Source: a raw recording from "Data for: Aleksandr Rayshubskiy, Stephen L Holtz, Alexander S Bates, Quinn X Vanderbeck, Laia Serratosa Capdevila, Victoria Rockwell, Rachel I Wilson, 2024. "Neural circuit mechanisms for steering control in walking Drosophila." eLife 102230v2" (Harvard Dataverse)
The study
The authors examine neural circuits for steering in walking Drosophila. This part of the deposit holds 177 two-photon trials of the central complex in living flies, from four experimental and four control flies. Labels suggest GCaMP6f in E-PG compass neurons and pump puffs (presumably ATP) meant to activate P-EN1 neurons through the ATP-gated channel P2X2.

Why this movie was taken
It is one control trial, inferred to carry the P2X2 transgene without a P-EN1 driver. Top: green is inferred GCaMP6f (calcium), magenta the red detector (source unknown). Bottom: green dF/F of the same field, black-red-yellow-white for 0 to 1.4, relative to each pixel's 20th percentile. 250 frames, 0.242 s each, 0 to 60.5 s. Inferred puffs at 1.9, 10.8, 18.3, 25.1, 32.4, 43.2 and 54.3 s, from an unlabelled channel. Each frame averages 3 volumes of 16 planes (nominal step 5 µm), so depths overlap. Smoothed, no motion correction: brain movement can change dF/F. Neuropil not named (possibly the ellipsoid body), and may extend out of the field; orientation and pixel size unknown. Walking is not shown.

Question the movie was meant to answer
Without a P-EN1 driver, does the level or position of the green signal change over the trial, and is any change related to the puffs?

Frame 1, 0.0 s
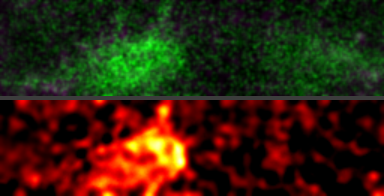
The signal probably comes from E-PG compass neurons, whose GCaMP6f brightens when calcium rises with activity. In other work, each E-PG cell arborizes in one wedge of the ellipsoid body and sends axons to the protocerebral bridge and gall. Recurrent excitation and broad inhibition hold one "bump" of activity around the ring, marking the fly's heading. P-EN1 neurons receive E-PG input in the bridge and project back to the ellipsoid body, offset by about a wedge, so unequal left and right P-EN1 activity pushes the bump around as the fly turns. ATP puffed onto P-EN1 cells expressing P2X2 would mimic that push. This fly presumably lacks the driver, so ATP should open no P2X2 in P-EN1; any movement should reflect the fly's own turning, sensory input, leaky expression or an effect of the puff itself.

Now, before the first puff, activity is already concentrated in one patch of neuropil, where dF/F is strongest along one flank, while a fainter labelled region further across stays near its baseline. This fits a subset of E-PG neurons being active, a standing bump, though overlapping depths prevent assigning wedges. Because each pixel is compared with its own low level, the active patch must be dimmer at other times in the trial.

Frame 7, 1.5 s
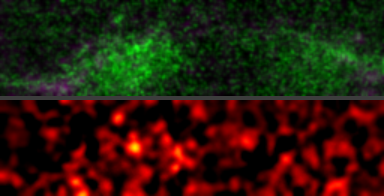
The active E-PG neurons fire a brief burst and then quieten, all before the first inferred puff at 1.9 s, so this change cannot be a response to ATP. Calcium climbs through most of the patch to a saturating peak near 0.5 s; about three quarters of it is gone by 1.2 s, leaving a weak trace at 1.5 s. A thin process leaving the top of the patch brightens and fades with it, as expected if calcium rises along connected neurites. Within the patch, the strongest signal shifts from the inner flank to the centre by 0.7 s, perhaps because different cells peak in turn.

The fall over about half a second is compatible with firing dropping sharply and GCaMP6f releasing its calcium. The labelled region across the field shows no matching rise, so the earlier "standing bump" was premature: activity may have moved to wedges outside the field, or collapsed. The whole brain shifts slightly at 0.2-0.7 s and settles back, perhaps because the fly moves. Because the opposite neuropil shifts too but does not brighten, the burst itself is probably calcium, not movement.

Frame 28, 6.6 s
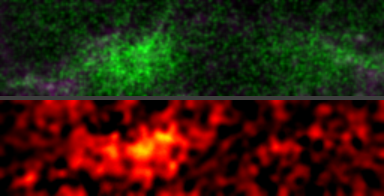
The E-PG neurites in this patch stay mostly quiet through the first inferred puff, then become moderately active about 4-5 s after it. Half a second after the puff, at 2.4 s, the patch sits near its baseline. A brief rise in the centre and inner flank runs from 2.7 to 3.2 s, peaks at 2.9 s about 1 s after the puff, and is gone by 3.4 s; smaller flickers follow near 3.9 and 5.1 s. Between 6.1 and 6.6 s, calcium climbs across most of the patch, most strongly in its centre and inner flank, but reaches less than half the first burst's peak.

Neither delay fits easily with direct P2X2 gating, which generally depolarizes cells promptly. The brief early rise could be a weak response or ordinary flickering activity, and one puff cannot separate them. The later rise more likely reflects ongoing compass activity, since the same neuropil was active before any puff. The labelled region across the field shows no comparable rise, which argues against uniform brightening. A returning bump or a local change in its strength could both explain this; without walking data, a turn remains a guess.

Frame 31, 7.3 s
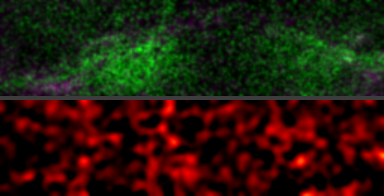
The E-PG neurites fall quiet again, ending this second bout of activity well before the next inferred puff at 10.8 s. Calcium drops first on the patch's outer side: by 6.8 s the strongest signal is confined to the inner flank. Most of the rise is gone by 7.0 s, with only a weak trace along the inner edge, and by 7.3 s the patch is within background flicker.

As in the first bout, the loss takes about half a second, compatible with firing falling sharply and GCaMP6f then releasing its calcium. The inward narrowing could mean that neighbouring E-PG cells stopped in turn as a bump moved off, but a slight brain shift would also exaggerate dF/F along the patch's edge. The labelled region across the field shows only scattered flicker, so no transfer of activity there is visible. Two bouts have now ended without a puff, so this compass activity can evidently switch off without ATP.

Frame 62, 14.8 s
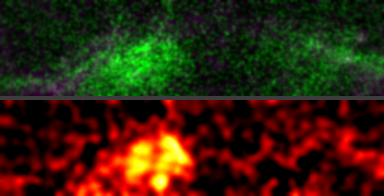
The E-PG neurites in this patch become strongly active a third time, after about six seconds in which they show no sustained activity. They are near baseline at 8.5 s, flicker weakly around the second inferred puff at 10.8 s, and are quiet by 11.4-12.4 s, dipping below their reference level near 13 s. Calcium then climbs between 13.6 and 14.8 s, most along the inner flank and through the centre. The neuropil also brightens in the fluorescence itself, so movement alone is an unlikely cause.

This bout again comes up to 4 s after a puff, much like the previous one, so a slow or indirect puff effect deserves more weight than I gave it, although the pre-puff bout shows that ATP is not required. Prompt P2X2 gating still fits poorly. At 9.7 s edges and processes brighten on both sides together while the whole brain is displaced, so this is tissue movement and not a bump visiting the other side. At 14.8 s the opposite region shows no matching rise, so recruitment remains local.

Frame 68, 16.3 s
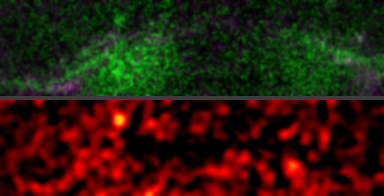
The E-PG neurites in this patch end their third bout unevenly, with the centre and inner flank falling quiet about 2 s before the next inferred puff at 18.3 s. At 15.1 s calcium is still high from the centre to the inner flank, and the outer side rises too. By 15.3 s the strongest signal is confined to the inner flank, with a lower band persisting along the patch's cropped edge, and by 15.6 s about half has faded. A broad rebound at 15.8 s, also present in the fluorescence itself, falls by half at 16.0 s, and the core is at baseline by 16.3 s, while the outer and lower neurites remain weakly raised.

This shutdown takes over a second, so the half-second falls of the earlier bouts are not a fixed rule. The rebound may be a brief return of firing; the brain holds nearly the same position through it, so sideways movement is unlikely. The lingering outer activity could mean that a bump left toward the cropped edge. A spot above the patch brightens intermittently and outlasts the core, as the outer neurites do, so it may belong with them. The opposite region shows no clear takeover.

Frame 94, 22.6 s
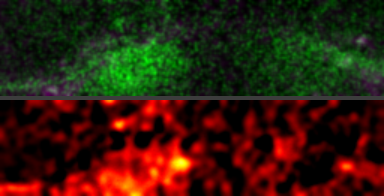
The E-PG neurites in this patch stay quiet for about five seconds, through the third inferred puff at 18.3 s, then become active a fourth time. The last weak outer and lower activity ends by 17.3 s, when nearly the whole patch falls below its reference level. At 18.5 and 19.4 s, just after the puff, the cells show only flicker. Calcium is again unusually low at 21.6 s, and by 22.6 s it has risen across the centre, the lower part and the inner edge. The neuropil brightens in the fluorescence too, supporting a real calcium rise, though the brain shifts slightly as the bout starts, which could exaggerate the lower and inner-edge peaks.

Three puffs have now each been followed by a bout roughly 3-5 s later, so a slow or indirect effect, such as sensing the puff and turning, is more plausible. Yet the last three bouts also come about 8 s apart, so spontaneous recurrence could match the puffs by chance. Prompt P2X2 gating remains poorly supported. The opposite region shows only scattered spots, so recruitment is again local.

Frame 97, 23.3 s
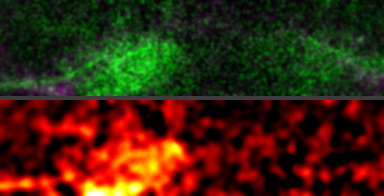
The E-PG neurites hold and strengthen their fourth bout, still before the next inferred puff at 25.1 s. By 22.8 s calcium has risen through most of the patch. At 23.1 s the upper and central part weakens while the lower part stays high, and by 23.3 s the centre and inner flank are strong again. Because the lower signal never drops out, the cells probably keep firing, as recurrent excitation within a bump would allow; the central dip could be a brief drop in firing or a small brain shift.

The strongest dF/F now lies along the cropped edge, so the active neurites probably continue out of view, although low resting fluorescence there would inflate the ratio. The thin outgoing process is also raised, as at 22.6 s, fitting calcium in connected neurites. The spot above peaks at 22.8 s and is gone by 23.3 s while the patch stays active, so it does not simply follow the bout. The opposite region only flickers, so activity remains local.

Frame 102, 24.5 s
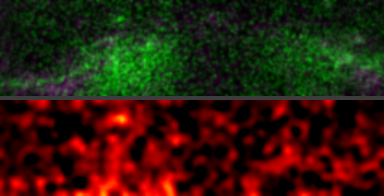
The E-PG neurites end the main part of their fourth bout: the centre falls quiet just before the next inferred puff at 25.1 s, while the lower and outer neurites stay weakly active. At 23.6 s calcium is still raised across the patch and along its outgoing process. By 23.8 s the upper centre has weakened while the lower part stays high, and by 24.3-24.5 s the core has lost most of its rise, leaving signal mainly along the cropped edge and the outer side. The outgoing process fades only partly, like these outer neurites, so it probably serves them more than the core.

The spot above brightens again at 24.5 s with the core quiet but the outer neurites raised, which fits a neurite belonging to that outer group. Activity lingering along the cropped edge could be a bump leaving the field there. The opposite region shows only weak, patchy signal, so no clear bump transfer is visible.

All three post-puff bouts have ended about 5-6 s after a puff, so their endings are as consistently timed as their onsets. A slow puff effect and roughly 8 s recurrence still both fit.

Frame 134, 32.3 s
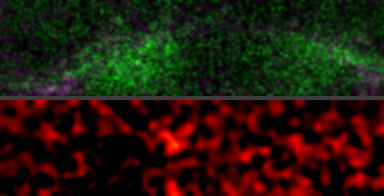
The E-PG neurites in this patch fire one brief burst after the fourth inferred puff at 25.1 s, then show only weak, uneven activity. The outer and lower neurites and their outgoing process, still raised at 24.8-25.3 s, fade by 26.5 s, so the puff starts no prompt activation. At 26.7 s calcium jumps within one frame across the centre and inner flank, exceeding the second bout's peak; it stays raised to 27.2 s and is gone by 27.5 s. The brain holds its position, so this is probably a short volley of firing that recurrent excitation did not sustain, or a bump passing quickly. Smaller rises follow at 29.9, 30.4 and 31.1 s, and by 32.3 s the patch is near its reference level.

The burst comes about 1.6 s after the puff, and only moderate flickers fall at the usual 3-5 s delay, which weakens the consistent timing I noted. It also comes only about 4 s after the fourth bout began, so 8 s recurrence is not a rule. The opposite region only flickers, so no bump transfer is visible.

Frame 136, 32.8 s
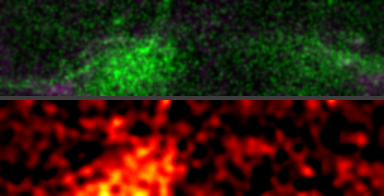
The E-PG neurites in this patch start a fifth bout, and for the first time a sustained rise coincides with an inferred puff, at 32.4 s. Calcium goes from near reference at 32.3 s to a narrow centre-to-lower rise at 32.6 s, then by 32.8 s spans the lower and central patch up to its inner flank. The neuropil brightens in the fluorescence as well, supporting a real calcium rise. The whole brain shifts downward by 32.8 s, perhaps as the fly moves, so the low upper outer side and strong lower band need not mean that neighbouring cells join in turn.

A prompt ATP effect through leaky P2X2, or a sensory or startle response to the puff, is now possible, but four earlier puffs had no such immediate effect, so coincidence is at least as likely. The bout comes over 7 s after the fourth puff, breaking the 3-5 s delay, and about 6 s after the brief burst that followed it, so any recurrence is irregular. The spot above and a thin process beyond the inner flank also brighten, probably partly from the shift. The opposite region only flickers.

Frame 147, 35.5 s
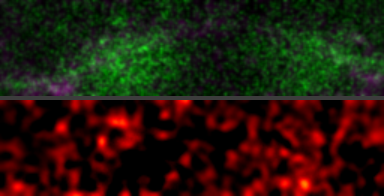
The E-PG neurites carry their fifth bout to a strong peak about 1.4 s after the fifth puff, then fall quiet from the core outward. By 33.3 s calcium is concentrated in the centre and inner flank, and by 33.8 s it is near the top of the dF/F range there. A thin process rising from the inner side of the patch brightens with it, so its brightening at 32.8 s now looks more like calcium in connected neurites than the depth shift I suggested.

This process dims by 34.0 s as the patch weakens. At 34.5 s the strongest remnant lies low on the outer side; most of the core's rise is gone by 35.0 s, weak outer and lower activity lasts to 35.2 s, and by 35.5 s the centre and inner flank are below reference. The brain has nearly returned to its usual position by 34.5 s, so a bump sliding outward toward the cropped edge is a reasonable reading, alongside simple decay at different rates. The opposite region shows only a weak, patchy rise at 35.0-35.5 s, too faint to establish bump transfer.

The bout's timing allows a puff effect, but it remains the only immediate match among five puffs.

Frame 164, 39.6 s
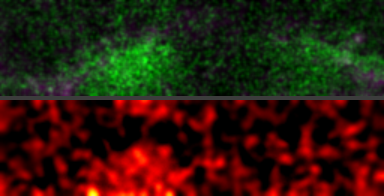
The E-PG neurites in this patch stay quiet for about four seconds, then become active a sixth time, with no puff nearby. Calcium sits well below the patch's reference level at 36.2 s and again at 38.9 s, with only flicker in between. By 39.6 s it has risen across the centre and lower patch, and the fluorescence brightens too. The upper margin stays low, so the neurites there may not yet have been recruited.

This onset comes about 7 s after the fifth puff and over 3 s before the next, which favours ongoing compass activity over puff-driven bouts. Counting the brief burst at 26.7 s, onsets have been roughly 4-8 s apart throughout, an irregular recurrence that could reflect a bump revisiting these wedges.

The lower part of the opposite region is faintly raised at 35.5-36.2 s, when this patch is low, but not at 38.9 s, when this patch is just as low. A consistent alternation, as a bump moving between sides would produce, is therefore not shown.

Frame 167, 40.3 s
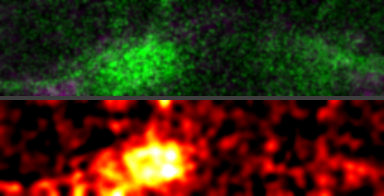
The E-PG neurites drive their sixth bout to one of the strongest peaks so far, about 8 s after the fifth puff and nearly 3 s before the next. A full-strength bout therefore needs neither a puff just before it nor, as the fifth bout might have suggested, a prompt response to ATP.

Calcium rises modestly by 39.8 s, then steeply: by 40.1 s it is high from the centre to the inner flank, and by 40.3 s most of this area nears the top of the dF/F range, while the outer side rises less. The upper margin, low at 39.6 s, has now joined. Sustained firing, with recurrent excitation recruiting neighbouring cells, would probably build calcium this way.

The outgoing process brightens from 40.1 s. At 40.3 s a narrow signal also extends upward from the inner part of the patch along a second process, probably a neurite of the strongly active cells. This is separate from the spot above the outer part, which is only weakly raised. The opposite region shows only weak, patchy signal, so activity remains concentrated here.

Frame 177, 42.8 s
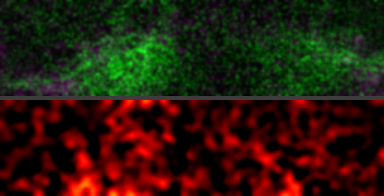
The E-PG neurites hold their sixth bout at high calcium for about two seconds, then shut down abruptly by 42.8 s, just before the next inferred puff at 43.2 s. This strong bout therefore both starts and ends without a puff just before it. It peaks around 40.8 s and stays strong through 41.8 s, as expected if recurrent excitation sustains firing in a bump.

The outer side and its outgoing process fade together by 42.0 s, while the centre and inner flank remain high until 42.3 s. The outer cells probably stop first, or the thin process clears calcium faster. The core's final loss takes about half a second, compatible with firing collapsing and GCaMP6f releasing its calcium. As it falls, the outer and lower neurites rise weakly again at 42.8 s, perhaps as activity passes to neighbouring wedges along the cropped edge.

The narrow signal above the patch is a process joining its inner side. It stays bright with the core at 42.0-42.5 s, after the outgoing process has gone, so the two processes probably serve different cells or wedges. The spot does not follow this pattern. The opposite region only flickers, leaving bump transfer unsupported here.

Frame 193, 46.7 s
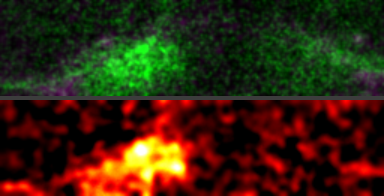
The E-PG neurites stay quiet after the sixth inferred puff at 43.2 s, then begin a seventh bout about 3 s later. Weak signal along the cropped edge at 43.5 s fades by 44.7 s, when much of the lower patch sits below its reference level, and only flicker remains through 45.9 s. By 46.7 s calcium nears the top of the dF/F range in the centre and inner flank. The neuropil brightens in the fluorescence and its outgoing process rises too, supporting real activity in connected neurites. Strong firing, probably reinforced by recurrent excitation, could produce so steep a rise.

The absence of a prompt response again argues against leaky P2X2 gating in cells that drive this patch. The delay resembles those after the first three puffs, but this onset also comes about 7 s after the previous one, within the irregular recurrence already seen, so it cannot separate a slow puff effect from chance. The opposite region shows only weak, patchy signal during the quiet spell, so bump transfer remains unsupported.

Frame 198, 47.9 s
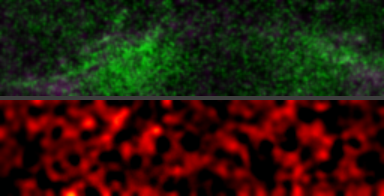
The E-PG neurites hold their seventh bout at high calcium for under a second, then shut down, with the last puff over 4 s past and the next not due until 54.3 s. The centre and inner flank stay strongly active through 47.4 s, when the peak lies along the inner flank. Recurrent excitation probably sustains this plateau. About half of the rise is lost by 47.6 s, and the patch is within flicker by 47.9 s. The outgoing process also fades after 47.4 s, fitting a shared loss of calcium in connected neurites as firing collapses.

The core's signal halves in about a quarter of a second, close to the roughly 0.3 s half-decay implied for GCaMP6f in hippocampal dendrites (PMC5138832), so firing probably stopped abruptly. The brain stays still in the plane, so no movement is needed to explain the drop. As the patch weakens at 47.6 s, the spot and the upper process brighten for one frame, which could be separate neurites or a small depth shift. The bout ends about 4.5 s after its puff, earlier than the first three post-puff bouts, further loosening any fixed puff timing. The opposite region shows only weak, patchy signal, so bump transfer remains unsupported.

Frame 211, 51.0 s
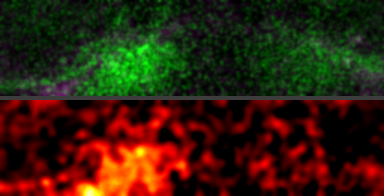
The E-PG neurites in this patch pass from weak activity through a deep trough to a strong eighth bout, nearly 8 s after the sixth puff and over 3 s before the next. Like the sixth bout, this onset needs no recent ATP puff.

At 48.8 s calcium rises modestly in the outer and lower patch and along its outgoing process, while the inner flank stays low. The outer cells therefore seem to fire without the core, as a bump centred beyond the cropped edge could produce. Weak signal remains at 49.6 s, but by 50.1 s nearly the whole patch falls below its reference level and dims in fluorescence. The brain does not shift within the plane and the opposite region does not dim, so inhibition of low-rate firing here is a likely cause, although a local depth shift cannot be excluded.

The patch is only weakly raised at 50.5 s, then brightens by 51.0 s, most in its centre and lower part, along with its process. Recurrent excitation could build this steep rise. It comes only 4-5 s after the previous onset, again an irregular recurrence.

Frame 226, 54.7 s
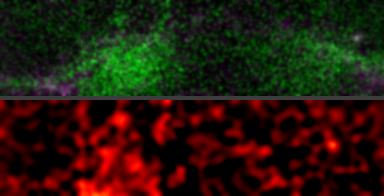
The E-PG neurites carry their eighth bout to perhaps the strongest peak yet, then narrow and lose it just before the seventh inferred puff at 54.3 s. Activity is broad but moderate at 51.5 s, saturates the dF/F range across most of the patch by 52.2 s, dips at 53.0 s and is strong again through 53.7 s. Recurrent excitation probably sustains this.

By 53.5 s the outer side and its outgoing process have faded while the centre and inner flank stay high. This inward narrowing fits a bump moving between neighbouring E-PG cells; the brain hardly shifts at this time, so movement is a poor explanation. About two thirds of the core's peak is lost between 53.7 and 54.2 s, before the puff, so the puff cannot have caused most of the fall. A partial rebound at 54.4 s lasts one frame and coincides with the puff, but by 54.7 s only a weak outer, lower remnant is left, so no sustained activation follows.

A thin process above the inner side stays raised from 52.2 to 53.9 s with the core, fitting a connected neurite. The more outer spot brightens at 51.5 s while that process is low, so I may have merged two structures earlier. The opposite region only flickers.

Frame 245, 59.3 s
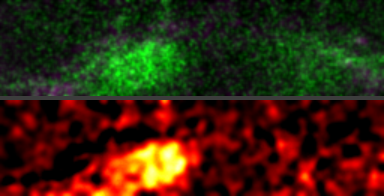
The E-PG neurites fall quiet after the seventh inferred puff at 54.3 s, then restart in two steps about 4-5 s after it. Weak outer signal at 55.4 s is gone by 56.1 s. At 56.9 s calcium rises modestly in the centre and inner flank, perhaps a brief burst that fails to sustain itself, because by 57.8 s most of the patch is below its reference level. A first, moderate rise fills the centre and inner flank at 58.3-58.6 s but largely collapses by 59.1 s. Calcium then jumps within one frame, and at 59.3 s it is high in the centre and inner flank. The fluorescence brightens in both steps. The collapse between them suggests that firing failed once before recurrent excitation rebuilt the bump.

The brain shifts downward between the two steps, perhaps as the fly moves, which accounts for part of the bright lower band and the low rim above the patch at 59.3 s. Again no prompt P2X2-like activation appears. Five of seven puffs have now preceded a bout by roughly 3-5 s, so a slow effect remains possible, but bouts have also arisen without that timing. The opposite region is weakly raised at 57.8 s, too faint to establish bump transfer.

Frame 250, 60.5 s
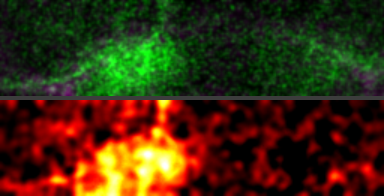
The E-PG neurites carry their ninth bout to a saturating peak, then spread it outward as the core weakens, and are still active when the trial ends about 6 s after the last puff. Calcium saturates the dF/F range in the centre and inner flank at 59.8-60.0 s; by 60.5 s that core is lower while the outer and lower parts are higher. The brain holds its position over this last half second, so tissue settling is a poor explanation; a bump drifting toward neighbouring E-PG cells, or those cells joining late, would do this.

The thin process above the inner side joins the patch continuously from 59.8 s and stays raised, strengthening the case for a neurite connected to the core. The opposite region only flickers.

Over the trial, activity clearly rises and falls without a P-EN1 driver, but no prompt, sustained response repeats across puffs. Five of nine sustained bouts began 3-5 s after one, yet calcium averaged over that delay is no higher than chance alignment would give, so ongoing compass activity is the simpler explanation.

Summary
In other work, E-PG neurons form a compass: each arborizes in one ellipsoid-body wedge, one bump of their activity tracks the fly's turns, and P-EN neurons project back to offset wedges and help move it (PMC5440168). Here the E-PG neurites of one patch, probably one side of the ring, alternated between high and low calcium, probably following their firing. A first, saturating bout was under way at 0.0 s and mostly over by 1.2 s. Other sustained bouts began around 6.1, 14, 22.5, 32.6, 39.6, 46.4, 50.8 and 58.3 s, with a brief burst at 26.7-27.2 s. Several fell within about half a second, but the third faded over more than a second, and the sixth and eighth lasted about three. Apart from the first, the peaks near the top of the dF/F range came in the second half (33.8, 40.8, 47.1, 52.2 and 60.0 s), and the neurites were still active at 60.5 s. The strongest calcium usually lay in the centre and inner flank, while the opposite neuropil never became comparably active. The brain shifted slightly as most strong bouts began, perhaps because the fly moved, but the opposite side shifted without brightening, so in-plane movement cannot explain the bouts. A bump repeatedly entering and leaving these neurites is the likeliest explanation, though changing activity in a fixed set of cells remains possible.

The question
Largely answered for this patch. Without a P-EN1 driver, the level changed strongly: the patch was active at 0.5, 40.8, 52.2 and 60.0 s and quiet at 17.3, 36.2 and 50.1 s. Its active part sometimes shifted (33.8-34.5, 53.5, 60.5 s), but no movement to the opposite side appeared. No consistent prompt response followed the puffs: only the 32.4 s puff coincided with a sustained onset, and brief rises about 1 s after the first puff and 1.6 s after the fourth did not repeat. By contrast, in a trial from an experimental fly with P2X2 in P-EN1 (inferred), the bump moved to the other side within about a second of each of three puffs. Bouts at 0.0, 39.6 and 51.0 s needed no recent ATP. Five of nine sustained bouts began 3-5 s after a puff, where about two would be expected by chance, but mean calcium over that delay was no higher than with shifted puff times. Slow or sensory effects are therefore not excluded but poorly supported. In another control fly, most bouts began one to two seconds before their puffs, so puff timing may depend on heading or behaviour. Inferred puff times and missing walking data prevent a firm conclusion.

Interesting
First, strong recruitment stayed on one side in this trial. The opposite cells can respond: in another trial of this fly, a bump held in this patch for half a minute, left through the cropped lower edge and reached the opposite side within about two seconds. The present bump therefore probably visited only part of the ring, or left the field below. Confidence is moderate. Imaging the whole ring while rotating a visual cue would test it.

Second, calcium fell below reference shortly before several bouts (12.9, 21.6, 38.9, 50.1 and 57.8 s), but also at 17.3, 19.2 and 36.2 s, well before the next onset. Inhibition may be strongest while the bump is elsewhere, but the dips do not reliably announce a bout. The brain did not shift consistently in the plane during them, though a depth shift remains possible. Confidence is low to moderate. Imaging with a calcium-independent marker, then silencing ring-neuron inhibition, would test this.

Third, two sets of neurites partly separated. The centre and inner flank rose with a process leaving above them; the outer and lower neurites rose with the side process and the isolated spot. The outer set stopped first at 42.0 and 53.5 s, but lingered or returned alone after the core fell at 16.3-17.0, 24.8-25.0, 35.2, 43.0 and 48.8 s. They may be neighbouring wedges that a bump crosses on its way out of the field. Confidence is moderate that the sets differ, low on direction. Wedge-resolved imaging with ball tracking could show whether these handovers follow turns.

